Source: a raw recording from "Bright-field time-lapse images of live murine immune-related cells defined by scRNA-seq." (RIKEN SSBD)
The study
The depositors filmed single live mouse cells in bright field, then isolated them with an automated cell picker and profiled them by single-cell RNA sequencing, which gave each cell its type. One set covers three cell lines (T cell, leukemia, hematopoietic progenitor); another covers primary blood CD4+ T, CD8+ T and B cells.

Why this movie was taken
It is one of many recordings in a collection pairing live-cell images with sequencing-defined types; it was not chosen for a particular event and may be uneventful. The centred cell is typed as the leukemia line, apparently imaged in a mixture of the three lines (inferred from the file name). Any other cell in view is of unknown type. No treatment or stimulus is recorded; medium, temperature and substrate are unknown. Greyscale transmitted light, 20x objective, one focal plane; brightness is optical contrast and depends on focus, not a reporter. 30 frames, 1 min apart, 0 to 29 min. The 32 x 32 µm crop was enlarged 4x (0.08 µm per pixel as shown), with one fixed contrast. It appears re-centred on the cell in each frame, so travel cannot be read and surroundings may shift.

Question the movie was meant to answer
No specific question is recorded; what do the cell's outline, surface and internal texture look like over 29 min, and do they change?

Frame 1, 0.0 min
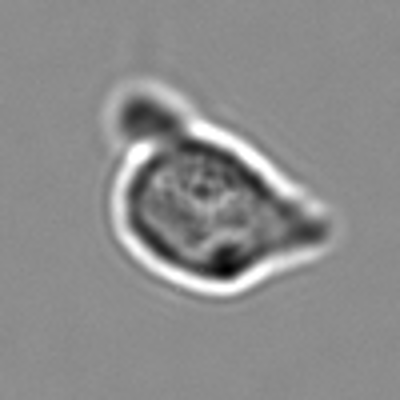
This is a single living mouse leukemia cell, typed by sequencing after filming. Like other blood-lineage cells, it should have a large nucleus, a modest rim of cytoplasm holding mitochondria and vesicles, and a thin actin-myosin cortex under the membrane. In other leukocytes, cortical tension rounds the cell up, local actin polymerization pushes out pseudopods, and hydrostatic pressure inflates blebs where the cortex weakens or detaches. No stimulus is recorded, so the movie probes spontaneous behaviour: whether the surface and interior remodel over 29 minutes.

At the start the cell is not resting as a sphere. Its body, roughly 11 µm across, draws out at one end into a blunt taper, while a separate lobe joins the opposite shoulder through a narrower neck. The taper is continuous with the body and could be a leading pseudopod or a trailing uropod; one frame cannot say which. The lobe is probably a pseudopod or bleb, though a small attached cell or fragment is possible. The cell edge is otherwise smooth and sharply bounded, suggesting an intact membrane. The finely mottled interior probably combines nuclear texture and organelles, with no clear nuclear border; the dense patch against the cortex near the base of the taper could be an organelle cluster or a membrane fold.

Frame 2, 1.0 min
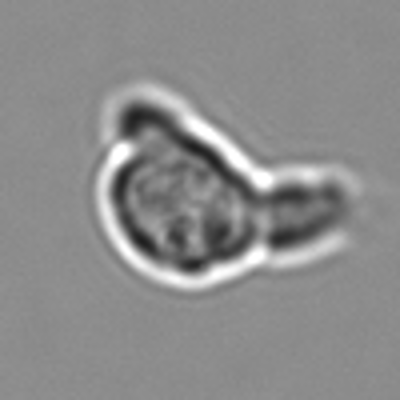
Within a minute the cell has remodelled its tapered end into a broad, blunt protrusion, roughly 6 µm long and 5 µm wide, set off from a rounder body by a slight waist. The narrow tip has spread severalfold, which favours active protrusion over a passively trailing tail, although direction of travel cannot be read. Actin polymerization probably pushes the membrane out here, with cytoplasm driven in by cortical contraction; a pressure-driven bleb could also expand this fast. The protrusion looks smoother inside than the body, so it is probably thin and organelle-poor, with the nucleus held back behind the waist.

At the opposite shoulder the lobe's neck has widened and its interior now merges with the body, making a protrusion of this cell more likely than an attached fragment. The dense cortical patch has given way to a smaller one plus two deeper patches, so organelles or membrane folds have probably shifted, though cell rotation or a focus change could contribute.

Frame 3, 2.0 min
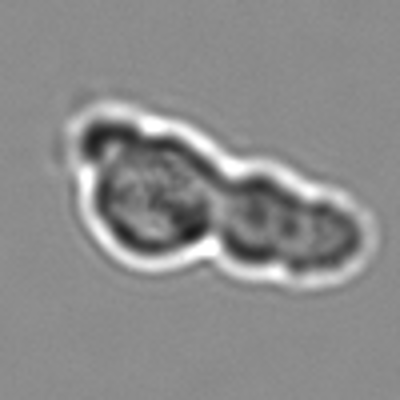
The cell is pouring its contents into the protrusion, which has roughly doubled to 11–12 µm, while the body has shrunk from about 11 to 9 µm across. That exchange argues for real flow of cytoplasm rather than stretching of membrane alone. Actin assembly at the tip, cortical contraction around the body, or both could drive it. The protrusion also has a shallow second notch partway along, as if it advanced in two pulses or is squeezed by local contraction.

Dense spots now lie inside the protrusion, so it is less organelle-poor than I suggested. Other dense material has gathered on the body side of the neck, perhaps organelles moving toward it or the nucleus being drawn up behind. The neck stays about 5 µm wide, so this does not look like a closing cleavage furrow. The smaller lobe persists and now sits nearly opposite the protrusion, suggesting a front–rear axis with the lobe as a possible uropod, although the missing travel information leaves direction unproven.

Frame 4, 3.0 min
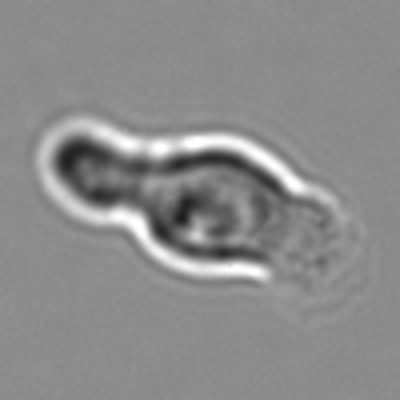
The cell has become clearly polarised: its front has flattened into a thin sheet, while the opposite lobe has grown into a rounded, necked knob about 6 µm long. The sheet, some 7 µm across, has lost the strong edge contrast of the thick protrusion and shows only faint arcs and scattered granules. It is probably a lamellipodium spreading on the substrate, driven by branched actin. Local membrane rupture could also erase edge contrast, but the sharply bounded body argues against general lysis.

The only narrow point, roughly 3–4 µm, now lies at the knob, and the bulky body continues straight into the sheet. Two flows could give this. If the 2-min waist is the same constriction, seen farther back, the body and probably the nucleus have been squeezed forward through it, as myosin contraction at the rear does in migrating leukocytes. If instead that waist reopened, some cytoplasm must have moved rearward, because the rear appendage has grown from about 18 to 48 µm² in outline. Re-centring hides which happened. Either way the knob is a likely uropod, which strengthens the front–rear reading, although travel itself remains unmeasured.

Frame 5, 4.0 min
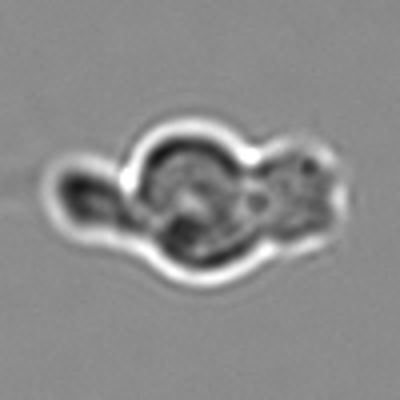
The cell has thickened its thin front into a blunt, granule-filled protrusion while its body rounds up, so the flat sheet lasted no more than about a minute. The front is still about 7 µm long and wide, no shorter than the sheet before it, but has recovered patchy edge contrast and holds dense granules. Cytoplasm therefore probably refilled the sheet, or the sheet lifted off the substrate as its actin was dismantled; a small focus change could exaggerate the effect. A bounded, granule-filled front makes membrane rupture, already unlikely, less likely still.

The body has widened from about 8.5 to 11 µm, and a shallow waist again sets off the front, probably because cortical tension is rounding the thick, nucleus-containing region. The rear knob persists, slightly smaller, behind a sharper cleft and a neck of roughly 3 µm; local myosin contraction could tighten it there. Dense material now sits against the cortex just ahead of this neck, perhaps clustered organelles. The front–rear axis therefore survives the loss of the sheet, which suggests polarity outlasts individual protrusions.

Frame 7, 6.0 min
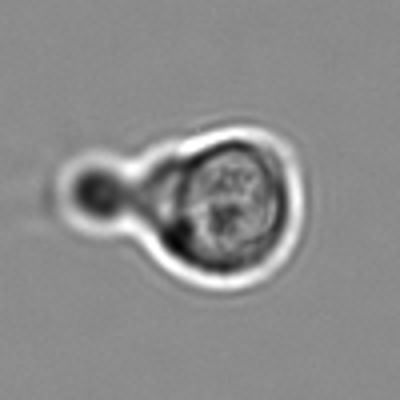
The cell has drawn its separate front and body into one rounded mass, leaving the rear knob as its only distinct appendage. By 5 min the waist is gone and the contents fill a broad wedge with an angular front; by 6 min that front is smooth and the cell has shortened from about 22 to 17 µm. Cortical tension probably pulled the front in as its actin support weakened, with cytoplasm from the two compartments mixing.

A curved inner boundary now closes off a mottled compartment about 8 by 10 µm. It could be the nucleus, with the denser patches perhaps nucleoli or condensed chromatin. On the rear side, however, the boundary is a dark rim beside a pale band, nearly as dark as the cell's own margin, so it could equally be the rounded body's edge seen where the tapering shoulder joins it. The dense cluster stays behind it, near the rear; in migrating T cells the microtubule-organising centre lies there, behind the nucleus [PMC2808253].

The knob has rounded to about 4 µm on a neck narrowed to about 2 µm, consistent with uropod constriction. It remains attached, and polarity persists without a distinct leading protrusion.

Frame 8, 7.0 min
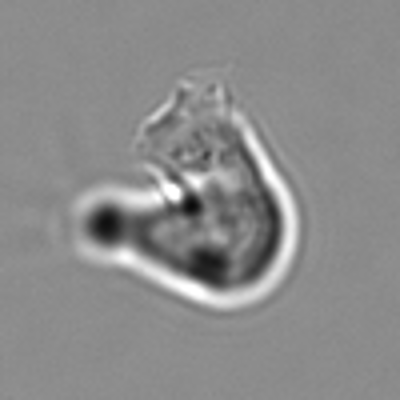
The cell has thrown out a new front, not opposite the knob but from its flank, roughly at a right angle to the earlier axis. The smooth, rounded mass has opened there into a thin, ragged-edged sheet about 8 µm long and wide, probably another actin-driven lamellipodium spreading on the substrate. Its angular margin and scattered granules resemble the sheet at 3 min and argue against a smooth bleb. The remaining cell edge stays sharply bounded, so general lysis is unlikely.

A deep cleft separates the sheet from the knob side, with a compact dense spot at its inner end, probably a membrane fold or trapped organelle. The knob's neck has widened from about 2 to 3 µm, suggesting relaxed constriction or inflowing cytoplasm rather than pinching off.

The 6-min compartment boundary is no longer traceable; if it was the nucleus, it has been deformed or moved out of focus. My earlier view of a persistent axis needs qualifying: the knob persists, but the front can reorient.

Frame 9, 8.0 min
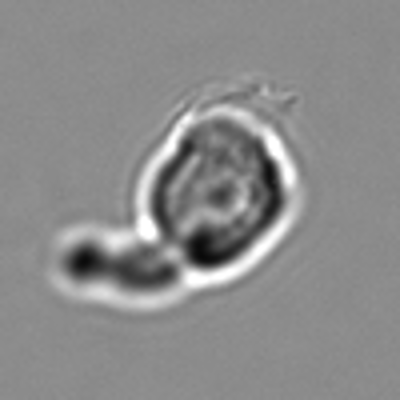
The cell has shifted its bulk into the side where the new front opened, leaving a longer, two-part tail. Where the sheet spread a minute ago there is now a thick, rounded, strongly bounded body about 11 µm across. Only a fringe and fine strands remain beyond it, probably sheet remnants, ruffles or retraction fibres. Cytoplasm probably filled the sheet as its actin was dismantled, while cortical tension rounded it up, much as after the 3-min sheet.

The tail is now about 10 µm long, with the old knob at its end and a new segment ahead of it. The main constriction, 3–4 µm wide, therefore lies farther forward, probably where the 7-min cleft cut inward. Myosin contraction there could squeeze contents forward, and the dense cluster again sits just ahead of it. The halves remain joined and very unequal, giving no clear sign of cytokinesis.

A dark spot ringed by paler material now marks the body's centre, possibly a nucleolus within the nucleus.

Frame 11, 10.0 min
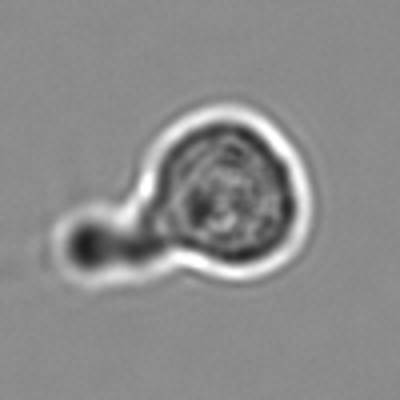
The cell has withdrawn its flank protrusion and rounded up, and it is now taking its tail back into the body. The fringe beyond the front shrank by 9 min and was gone by 10 min, leaving a smooth edge. The body has gone from about 12.5 by 10.5 µm to nearly circular, 11 µm across. Probably front actin was dismantled and cortical tension, no longer opposed, pulled the surface round.

The tail has shortened from about 10 to 7–8 µm, mostly by its near segment merging into a conical shoulder; the end knob remains. At 9 min a sharp line crossed the junction like a partition, but by 10 min the shoulder was broad and continuous. It was therefore probably a membrane fold or overlapping edge, which further weakens cytokinesis.

The dense cluster has left the cortex and moved inward, perhaps carried by returning cytoplasm or by rotation of the contents. The ringed central spot did not persist, so my nucleolus reading at 8 min is doubtful.

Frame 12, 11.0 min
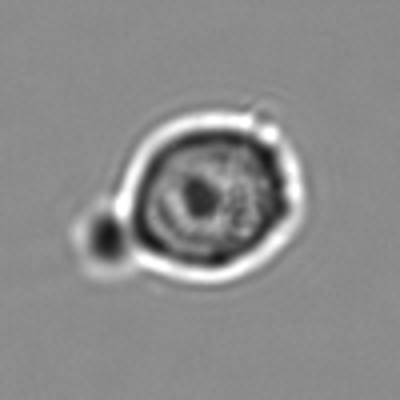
The cell has taken most of its tail back into the body. The shoulder and near tail segment are gone, leaving only the end knob, about 3.5 µm across, pressed against the surface. The body has meanwhile grown from about 11 µm across to 12.5 by 11 µm, consistent with returning cytoplasm and membrane. Relaxed constriction at the tail base, with cortical tension rounding the surface, could drive this. A pale line now separates knob from body, so the neck is either very short and hidden or severed; one frame cannot decide.

The side away from the knob has become slightly angular and carries a new bead about 1.5 µm wide, probably a small bleb or ruffle, perhaps the start of renewed protrusion.

The dense inner patch is now a compact, roughly 3 µm spot near the body's centre. It may be the same organelle cluster, gathered or brought into focus; a nucleolus or vacuole remains possible. Granules fill the side away from the knob, while curved bands lie toward it, so the contents have rearranged or rotated.

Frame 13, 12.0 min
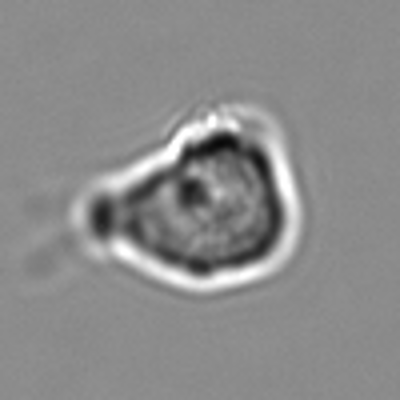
The cell has drawn its rounded body into a wedge that tapers into the knob, so it is polarised again along the body-knob axis. One boundary now runs smoothly around both, which makes severing, left open at 11 min, unlikely. The knob has flattened to a cap about 2 by 3.5 µm, and a broad shoulder reaches it, probably because its base widened and its contents are merging with the body.

The flank that carried the small bead has become an uneven, scalloped margin about 5 µm long, with a faint bulge 2–3 µm wide beside it. The bead was therefore probably an early sign of renewed surface activity. Scalloping favours actin ruffles, while the bulge could be a thin lamella or a bleb; neither yet forms a full front.

The dense spot persists but is smaller, about 2.3 µm, and less uniform, consistent with an organelle cluster shifting or tilting. Two blurred strands trail from the knob's tip. Fainter ones trailed from it at 4–7 and 10 min, so thin strands of the cell's own membrane are likelier than passing debris.

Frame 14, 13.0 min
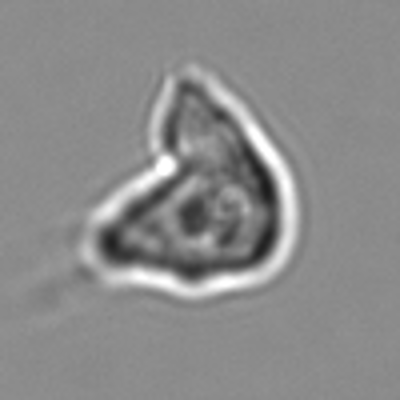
The cell has built a new front from its scalloped flank, a tapering protrusion about 7.5 µm long, broad at the base and narrowing to a blunt tip. The active margin at 12 min therefore preceded a real protrusion, again at an angle to the knob axis, as at 7 min. Its pointed, straight-sided form favours actin-driven extension over a rounded bleb. Strong edge contrast along its sides suggests it is thicker than the earlier sheets, while the faint tip may be thinner. A sharp notch marks its base on the knob side, where the cortex may be held back by contraction or adhesion.

The knob has lost its neck and become a pointed corner of the body, with its contents now continuous with the rest. This supports reabsorption and further argues against severing. Cytoplasm from this rear probably helps fill the front, but the dense spot stays in the body, now beside a curved, ring-like structure about 3 µm across, perhaps a vacuole or a nuclear fold. The strands still trail from the old knob. They stay blurred, whereas the earlier sheets showed fine, in-focus detail, so they are probably a thin tail raised off the substrate; retraction fibres lying on it should look sharper.

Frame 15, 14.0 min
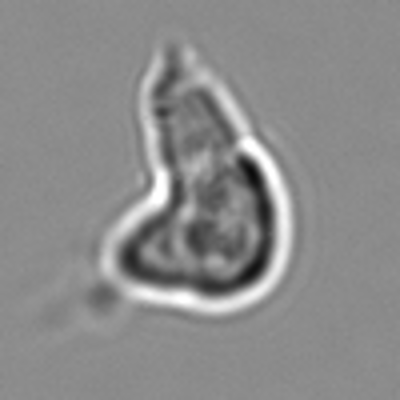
The cell keeps extending its new front while drawing in the old rear. The front has lengthened from about 7.5 to 11–12 µm, is 7–8 µm wide at its base and fades at a narrow tip, probably a thin region where actin is still assembling. Granular, strongly bounded material behind the tip suggests that cytoplasm is following it.

The former knob corner has shortened and rounded, further supporting reabsorption, perhaps with cortical contraction there helping to feed the front. The notch on that side has opened into a smoother bend, while a new kink on the opposite flank separates front from body. The base remains broad, so this kink could be local contraction or adhesion rather than a closing constriction.

The dense spot has become a diffuse patch in the rear body and the neighbouring ring is no longer distinct, which weakens the vacuole reading; deformation, rotation or focus could explain both. A blurred strand still trails from the old corner and carries a bead about 2 µm wide close to the cell. It is probably the thin, out-of-focus remnant of the tail, so reabsorption is not quite complete.

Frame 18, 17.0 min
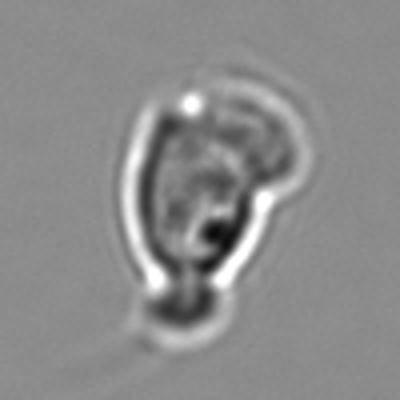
The cell runs through another protrusion cycle, pushing its contents forward and squeezing out a new rear knob. The tapered front first became a blunt finger about 9 µm long on a neck narrowed to roughly 5 µm, so I was too quick at 14 min to discount constriction at its base. By 16 min that neck had reopened to about 7 µm and the finger had flattened into a thin, granular sheet, probably a lamellipodium. By 17 min a thicker lobe bulges to one flank there, probably as cytoplasm refilled the front.

The old rear corner was absorbed into a broad, blunt base, which in the last minute pinched into a knob about 6–7 µm wide on a neck of roughly 4 µm. Uropods are therefore rebuilt too. Myosin contraction is likely; the front neck may alternatively have shifted rearward as the body flowed through it, but re-centring hides this.

The dense spot is distinct again at 15 and 16 min, still central, and by 17 min lies just ahead of the neck, as at 4 and 8 min. Its move rearward therefore coincides with the new knob. Blurred strands still trail from the rear, probably thin tail membrane above the focal plane.

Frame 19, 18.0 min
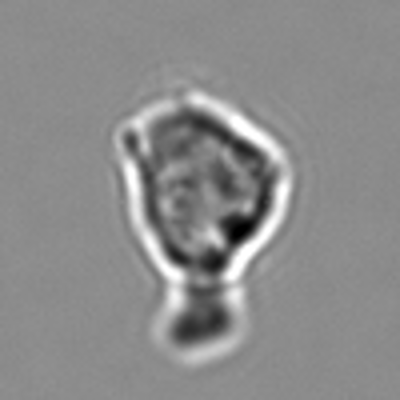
The cell has pulled its flank lobe back in and tightened its front while keeping the new rear knob. The lobe's bulge and its notch are gone, leaving an angular front with strong edge contrast along most of it, so the thin region has probably thickened again as front actin was dismantled. The corners may be points still held by adhesion or stiffer actin. At the one opposite the lost lobe, a small pocket about 2 µm long could be a membrane fold, a ruffle or the start of another protrusion.

The knob has lengthened from about 5 to 6 µm behind a more tubular neck, still roughly 3–4 µm wide, consistent with sustained rear contraction. A faint band crosses the neck, but a similar line at 9 min proved transient, so it is weak evidence for severing.

The dense cluster now lies against the cortex, and a second patch sits at the neck entrance, suggesting that organelles crowd there. The trailing strands are no longer visible; they may have been drawn into the lengthening knob, or have detached or moved farther out of focus.

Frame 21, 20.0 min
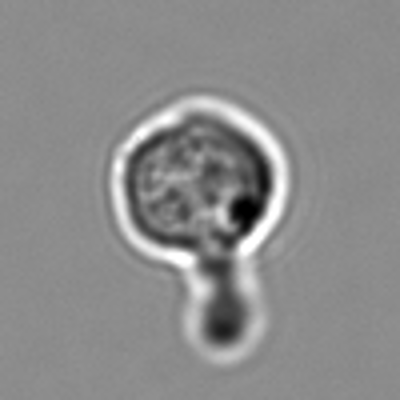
The cell stretches at both ends and then draws both in again. By 19 min a granular sheet about 8 µm wide and 3–4 µm long opened ahead of the thick body, with the weak, ragged edge of the earlier probable lamellipodia, while the rear knob drew out into a tail about 9 µm long. By 20 min the sheet was gone, and the body had rounded to about 12 µm across, probably because front actin was dismantled and cortical tension took over, as at 10 min.

The tail began to shorten as the front collapsed, to about 7.5 µm at 20 min, though it is still longer than at 18 min and ends in a rounder knob. Its neck hardly changes width, so stretching between a forward-moving body and a held tip explains the lengthening at least as well as tightening of the neck. Material runs continuously through the neck and the 18-min band is gone, further weakening severing.

The dense cluster stays beside the neck, compacted to about 2.5 µm. A pale curve partly hugs it, perhaps an indented nucleus beside centrosomal organelles, which lie behind the nucleus in migrating T cells [PMC2808253], though an optical fringe is possible.

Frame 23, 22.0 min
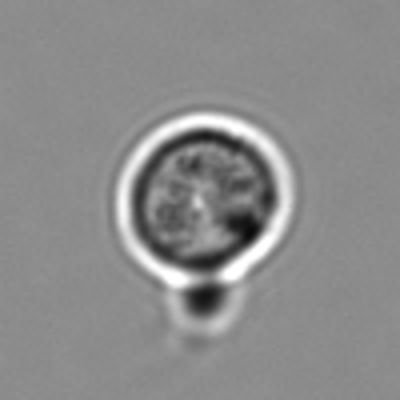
The cell is taking its tail back in and becoming a sphere, continuing the shortening that began by 20 min. Most of the tail goes in the first minute: its neck disappears and its length falls from about 7.5 to 4–5 µm, then to about 3.5 µm by 22 min. The body stays angular at 21 min, then turns nearly circular, but it stays about 12 µm across while the whole cell's outline loses about a tenth of its area. The returning cytoplasm has therefore probably gone into height rather than width. Relaxing neck myosin, or a tip losing its adhesion, would let cortical tension recover membrane and cytoplasm; tilting of the tail could exaggerate the shortening.

A pale line and dark body rim now separate the knob from the body. A similar line at 11 min was followed by reabsorption, so a very short or overlapped neck is likelier than severing, which remains possible. A blurred smear beyond the knob could be a thin strand of tail membrane out of focus.

The dense cluster keeps its rear-flank position against the cortex but becomes looser and less uniform by 22 min, through dispersal, rotation or focus. No front is visible, so this is probably another rounded pause between protrusion cycles.

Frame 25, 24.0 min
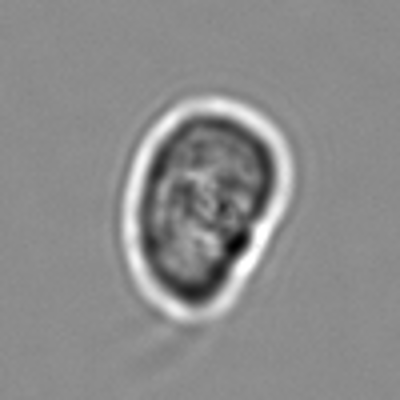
The cell ends its rounded pause within a minute, pushing out a new bulge while finishing reabsorption of its knob. At 23 min a smooth crescent, about 2 by 7 µm, swells from the flank ahead of the dense cluster, and a curved line inside it follows the former cell edge. That pattern favours a pressure-driven bleb, with membrane lifted off a cortex left behind, over the ragged lamellipodia seen earlier, although an overlapping membrane fold could look similar. Blebs elsewhere grow within tens of seconds [PMC9337749], so this one could have formed between frames. By 24 min the line is gone and the bulge has become part of a broad, rounded end.

The knob's contents are continuous with the body at 23 min, so it was not severed. A minute later the knob has merged into a blunt rear, leaving an oval about 15 by 10 µm. Relaxed neck contraction probably allowed this. The dense cluster, now about 2 µm, stays at the cortex beside a shallow flank indentation, possibly marking local contraction. Faint, blurred strands still trail from the rear, so a thin tail may remain above the focal plane.

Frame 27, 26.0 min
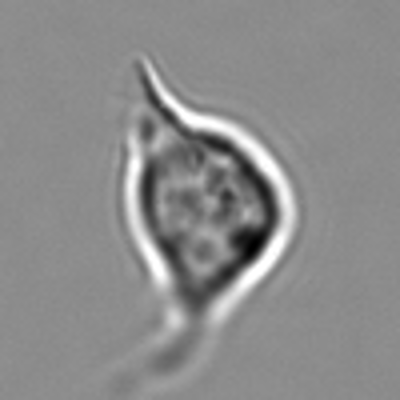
The cell stays smooth for a minute, then within the next minute polarises at both ends. At 25 min it is an even oval with the flank indentation gone. By 26 min its front is drawn out into a tapered spike about 7 µm long, with a small, weakly edged patch about 2 µm wide at its base that holds a granule. Actin probably drives this; the spike could be a stiff bundle or the folded edge of a very thin sheet, and its point argues against a bleb.

The rear tapers through a neck about 2 µm wide into a faint, blurred tail about 9 µm long. Rear contraction, or an adhesion holding the tip as the body moves on, could stretch it. The tail continues from the faint rear material seen at 24 min, which supports a thin tail kept out of focus rather than complete reabsorption.

The dense cluster keeps its place at the rear-flank cortex, while a ring about 2.5 µm across near the neck may be a vacuole.

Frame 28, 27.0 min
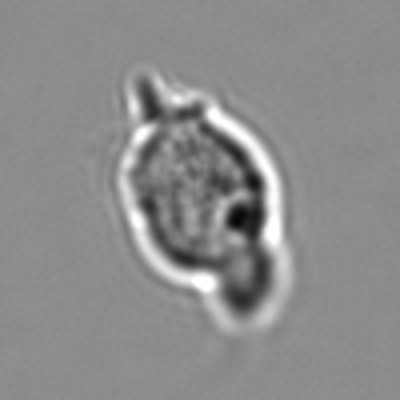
The cell has withdrawn the extensions it made at both ends a minute ago, much as in earlier cycles. The tapered spike and the weakly edged patch at its base are gone, leaving a blunt finger about 3.5 µm long beside a low, uneven ruffle. The finger may be the shortened spike or a fold of collapsed membrane. Front actin was probably dismantled, and the spike's quick loss makes a long-lived stiff bundle less likely.

The long, thin tail has been replaced by a knob about 5 µm long and 4 µm wide, while the tapered rear has rounded. Cortical recoil, perhaps after a tip adhesion failed, could gather the tail into a knob. The knob's base, however, lies only 3–4 µm from the dense cluster, where the tail's neck lay about 7 µm from it, so unless the cluster moved, contraction has pushed out a new bulge at a different place. Its softer edge suggests it lies partly out of focus, so tilting may exaggerate the shortening.

The dense cluster is now a compact spot about 2 µm across, slightly inside the cortex and partly enclosed by a pale arc, perhaps an indented nucleus or a vacuole edge. The ring near the old neck is not recognisable, weakening my vacuole reading.

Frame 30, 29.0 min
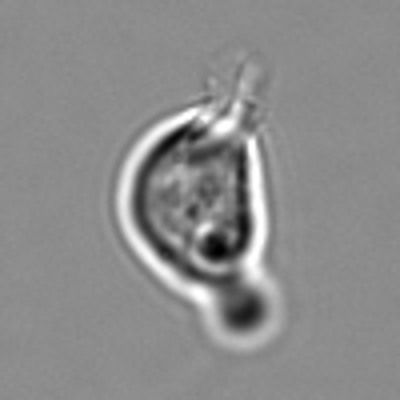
The cell ends the movie still cycling, first filling a thick front and then drawing it back while its rear keeps a knob. By 28 min the finger and ruffle have merged into a broad, tapering front, with cytoplasm probably flowing in behind. A minute later the body has shortened from about 15 to 12.5 µm and closed to a blunt edge, beyond which only a narrow, ragged fringe and a strand about 5 µm long remain. These could be collapsed ruffles and retraction fibres, as at 8 min, or the start of another thin, actin-driven front. One flank has straightened while the other bulges, suggesting uneven cortical tension or adhesion.

The tail lengthens to about 7 µm, then gathers into a rounder knob about 4 µm across, probably through recoil or neck constriction. It stays attached, though partly out of focus.

The dense cluster stretches into a wedge along the cortex, then compacts to about 2.3 µm ahead of the neck. Its nearly complete pale ring weakens the indented-nucleus reading and favours a vacuole edge or optical fringe.

Over 29 min, fronts last only minutes, while rear appendages are repeatedly lost and rebuilt. No division or general lysis is visible.

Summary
This leukemia cell repeatedly builds a front, fills it with cytoplasm and withdraws it, probably through competition between actin-driven protrusion and cortical contraction. No molecule was labelled, so that mechanism is inferred from other leukocytes. At 0–2 min the contents poured into a growing protrusion. Thin, granular sheets, probably lamellipodia, opened at 3, 7, 16 and 19 min and had thickened or vanished a minute later; the front at 26 min was mainly a spike, and a ragged fringe remained at 29 min. Between protrusions the cell became compact, at 6 min, or nearly round, at 10 and 22 min. New fronts opened away from the knob axis at 7 and 13 min, so polarity could reorient. The rear made a necked knob, probably a uropod, that was absorbed by 13–14 min except for blurred strands, rebuilt by 17 min, longest at 19 min and largely absorbed by 24 min. A tail was clear again at 26 min and a knob remained at 29 min. The cell kept a sharply bounded body throughout, without division or general lysis.

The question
The movie answers the question clearly for the outline, partly for the surface and only weakly for the interior. The outline changes within single minutes, between tapered (0, 12 min), compact with a knob (6, 20 min) and sheet-fronted (3, 16 min). The surface is mostly smooth, with local scalloping at 12 min, ragged sheets, and a probable bleb at 23 min. The interior is mottled and shifts constantly, with a dense cluster the most recognisable feature. A compartment at 6 min may be the nucleus or only the rounded body's edge. One focal plane cannot separate rearrangement from rotation, and re-centring hides whether the cell migrates. Three other leukemia-line cells filmed the same way ranged from nearly static to strongly shape-changing, so this activity is not a fixed trait of the line.

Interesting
1. The dense cluster often lies just ahead of the rear neck (4, 6, 8, 17, 20, 29 min), though it was nearer the cell's centre from 10 to 16 min, while the first knob was absorbed. It could be centrosome-associated organelles or lysosomes, which gather behind the nucleus or in the uropod of other leukocytes [PMC2808253, PMC8184920], or a vacuole or lipid-rich body. I am fairly sure of the recurring position, unsure of its identity. Live centrosome, lysosome and lipid dyes with z-stacks would test this.

2. Front and rear may be only loosely coupled. The rear appendage lengthened just as the front thinned or extended at 3, 19 and 26 min and shortened a minute later, yet at 7 min a new front opened at the flank without the knob growing, and at 16 min a sheet opened with no knob at all. I am moderately confident. Imaging F-actin and myosin every few seconds, then inhibiting Arp2/3 or ROCK, would test this.

3. The knob has softer edges than the body whenever it is distinct, and the strands behind it are blurred while the front sheets show fine detail. The rear may therefore be raised off the substrate while the front spreads on it. Confidence is low to moderate, because thickness also alters contrast. Confocal stacks with interference reflection imaging of substrate contact would decide.

